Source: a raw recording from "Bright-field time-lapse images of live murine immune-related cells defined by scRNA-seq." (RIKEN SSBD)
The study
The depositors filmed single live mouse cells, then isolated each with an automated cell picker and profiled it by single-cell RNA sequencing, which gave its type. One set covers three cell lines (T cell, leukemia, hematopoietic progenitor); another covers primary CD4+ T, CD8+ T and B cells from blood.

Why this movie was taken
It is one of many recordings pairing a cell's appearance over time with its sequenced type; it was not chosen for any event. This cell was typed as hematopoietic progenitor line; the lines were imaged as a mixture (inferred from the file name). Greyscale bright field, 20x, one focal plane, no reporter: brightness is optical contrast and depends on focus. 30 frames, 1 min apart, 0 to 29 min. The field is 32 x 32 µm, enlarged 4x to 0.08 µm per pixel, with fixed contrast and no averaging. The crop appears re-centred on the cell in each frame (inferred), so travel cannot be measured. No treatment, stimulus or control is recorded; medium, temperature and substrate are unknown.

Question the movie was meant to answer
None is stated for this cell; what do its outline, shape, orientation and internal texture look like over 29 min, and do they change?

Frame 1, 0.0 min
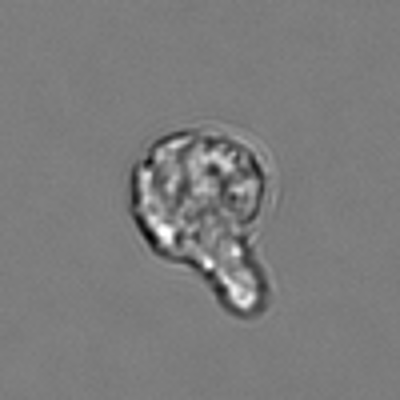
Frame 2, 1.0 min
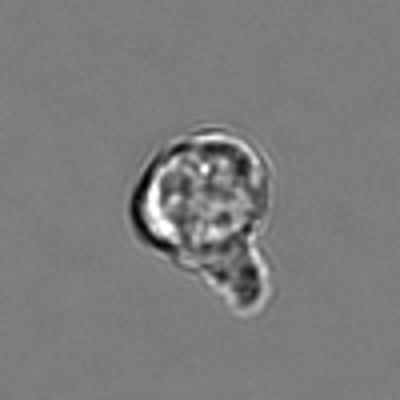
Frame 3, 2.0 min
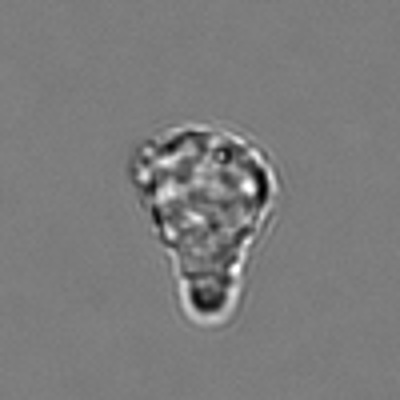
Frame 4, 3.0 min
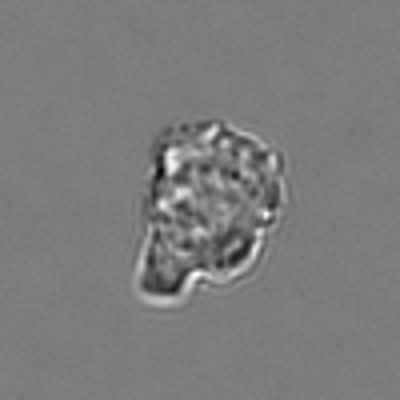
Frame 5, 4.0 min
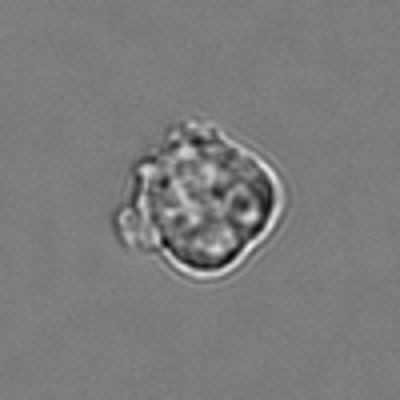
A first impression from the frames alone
A process of nearly constant width returns after each interval without one, so it may be one lasting structure. The cell shows a process about 4 µm wide at 0-3, 10-16 and 18-29 min, with brief apparent widening to 5-6 µm when it is rounded or blurred. Its length, texture and angle vary far more than its width, and usually only one such structure is prominent. New blebs or pseudopods arising at random would be expected to vary more in width. Inference: one stable tail, perhaps with a specialised neck or cortex, that is tipped out of view, shortened and re-extended. The rival reading is that polarity is lost and rebuilt at a site with similar mechanics. Notes from three other recordings of this line found nothing projecting more than 3 µm, so this may be a cell state rather than a trait of the line.

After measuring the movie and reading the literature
A blood progenitor's stub disappears and comes back
In one filmed mouse blood-progenitor cell a single dominant finger-like stub was lost to view twice and seen again twice, but neither its width nor the place where it came back shows that it was the same structure each time.

White blood cells and their precursors often polarise, drawing one end out into a stub, the uropod. The cell in this movie, typed as a mouse progenitor line, carries one dominant stub. The first reader proposed a single lasting structure because its width is nearly constant.

The tests that would decide this, a z-stack through a disappearance and a marker for the stub's cortex, cannot be run. Those that can be run do not support it. Width averages about 4 um but ranges from about 2 to 5; its variation (CV 0.14-0.35) overlaps that of length (0.23-0.33) and exceeds it among long processes. Resolution and the definition of a process supply part of the sameness. The stub is in turn tapered, necked, strand-like and blunt. It does not return near where it was last segmented more closely than chance: the two offsets are 56 and 135 degrees, and randomly placed returns do as well 56% of the time. With two events this is a weak test, but it gives no support.

What is seen is simpler. A substantial process is segmented in 23 of 30 frames, in three bouts. Inside a bout it moves smoothly, at most 42 degrees per minute. In the first bout it sweeps round the outline while shortening from 4.8 to 1.7 um; two later frames show only several bumps. The body's outline is a little larger when the process is missing, which leans towards resorption but is partly built into the segmentation.

The second absence may be a projection effect. At 17 min a bright spot lies inside the outline at the angle the process had a minute before, and a bright process emerges on the other side for three frames. The brightness is clipped and a stricter test does not detect the spot in the first of those frames, so this is a plausible inference and not a demonstration. The single plane and re-centred crop could themselves create a disappearance and hide travel; no averaging or frame repetition is involved.

None of three other progenitor cells or one T-line cell has such a process; one leukemia-line cell has a similar knob, tracked in 23 of 30 frames. Whole-movie angular persistence also occurs in two process-free cells, so it is not a signature of a lasting stub.

The record reports nothing on this. The nearest paper opened shows uropod-like protrusions that come and go while marker proteins stay clustered in drug-treated T cells (PMC2808253). Round leukocytes with polarised markers (PMC7010256), pre-assembled flotillin platforms (PMC2794375) and reversible stable blebs (PMC4328143) are also known. What remains is an untreated example in one cell: a new case of a known kind, with identity across the gaps undecided.

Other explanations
(1) Polarity lost and rebuilt elsewhere: for - frames 8-9 show several bumps and no process; larger body area without process; return offsets no better than random. Against - only the smooth sweep up to frame 6-7. About 0.55 for gap 1, 0.35 for gap 2.
(2) Independent random blebs throughout: against - one dominant process lasting 8 and 12 frames, within-bout steps at most 42 deg. About 0.1.
(3) Stable bleb (contractility-driven pear shape) rather than uropod: for - pear/tapered frames 3, 10-11; against - narrow granular necked knob. About 0.25.
(4) Attached debris, vesicle or apoptotic body: against - smooth taper into the body, extension and retraction. About 0.05 here; not excluded for the leukemia knob.
(5) Similar width from measurement: 0.32 um native pixels, halo, and selection of parts narrower than about 7 um; explains part of the sameness.
(6) Frame-18 spot is an unrelated defocused bleb or vacuole on the body: for - fails the compact-blob test, clipped; against - same angle as frame 17. About 0.35.

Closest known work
Nearest, PMC2808253 (opened): nocodazole-treated human CCRF-CEM T cells form small uropod-like protrusions that appear and retract, with turning, while uropod receptors and phospho-ERM stay clustered. Same: transient process, possible lasting domain. Differs: drug, CXCL12, ICAM-1, markers. Left as new: only a drug-free descriptive example in one mouse progenitor-line cell.
PMC7010256 (opened): CLL cells polarise spontaneously; 12.8% and 5.2% (two patients) were round with polarised CD50/CXCR4; cites uropods in HSPCs. Differs: no tracking of one process through loss and return.
PMC2794375 (opened): pre-assembled flotillin platforms in non-activated hematopoietic cells, also in uropods; leaves open whether the platform site becomes the uropod.
PMC4328143 (opened): zebrafish progenitors, reversible stable-bleb pear shape, also in suspension. Differs: species, one large front bleb.
PMC3619129 (not opened, abstract): ERM and flotillin cooperate in T cell uropods.

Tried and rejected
Width constancy over 3 radii x 3 thresholds: not robust. Site memory: return offsets no better than random, n=2. Extrapolated sweep: missed by about 82 deg. Texture co-rotation: positive control passed, real data uninformative. Body-area test: leans to resorption, confounded. Compact bright-blob test: positive in 19-21, negative in 18 and in all other movies. Earlier argument from whole-movie angular persistence dropped as support for lasting identity, because it also occurs in two process-free cells. Disk openings gave no output and were replaced. Leukemia measurements in checks contaminated, replaced by a check. Literature searches for hand-mirror cells and magnupodia gave no closer open paper.

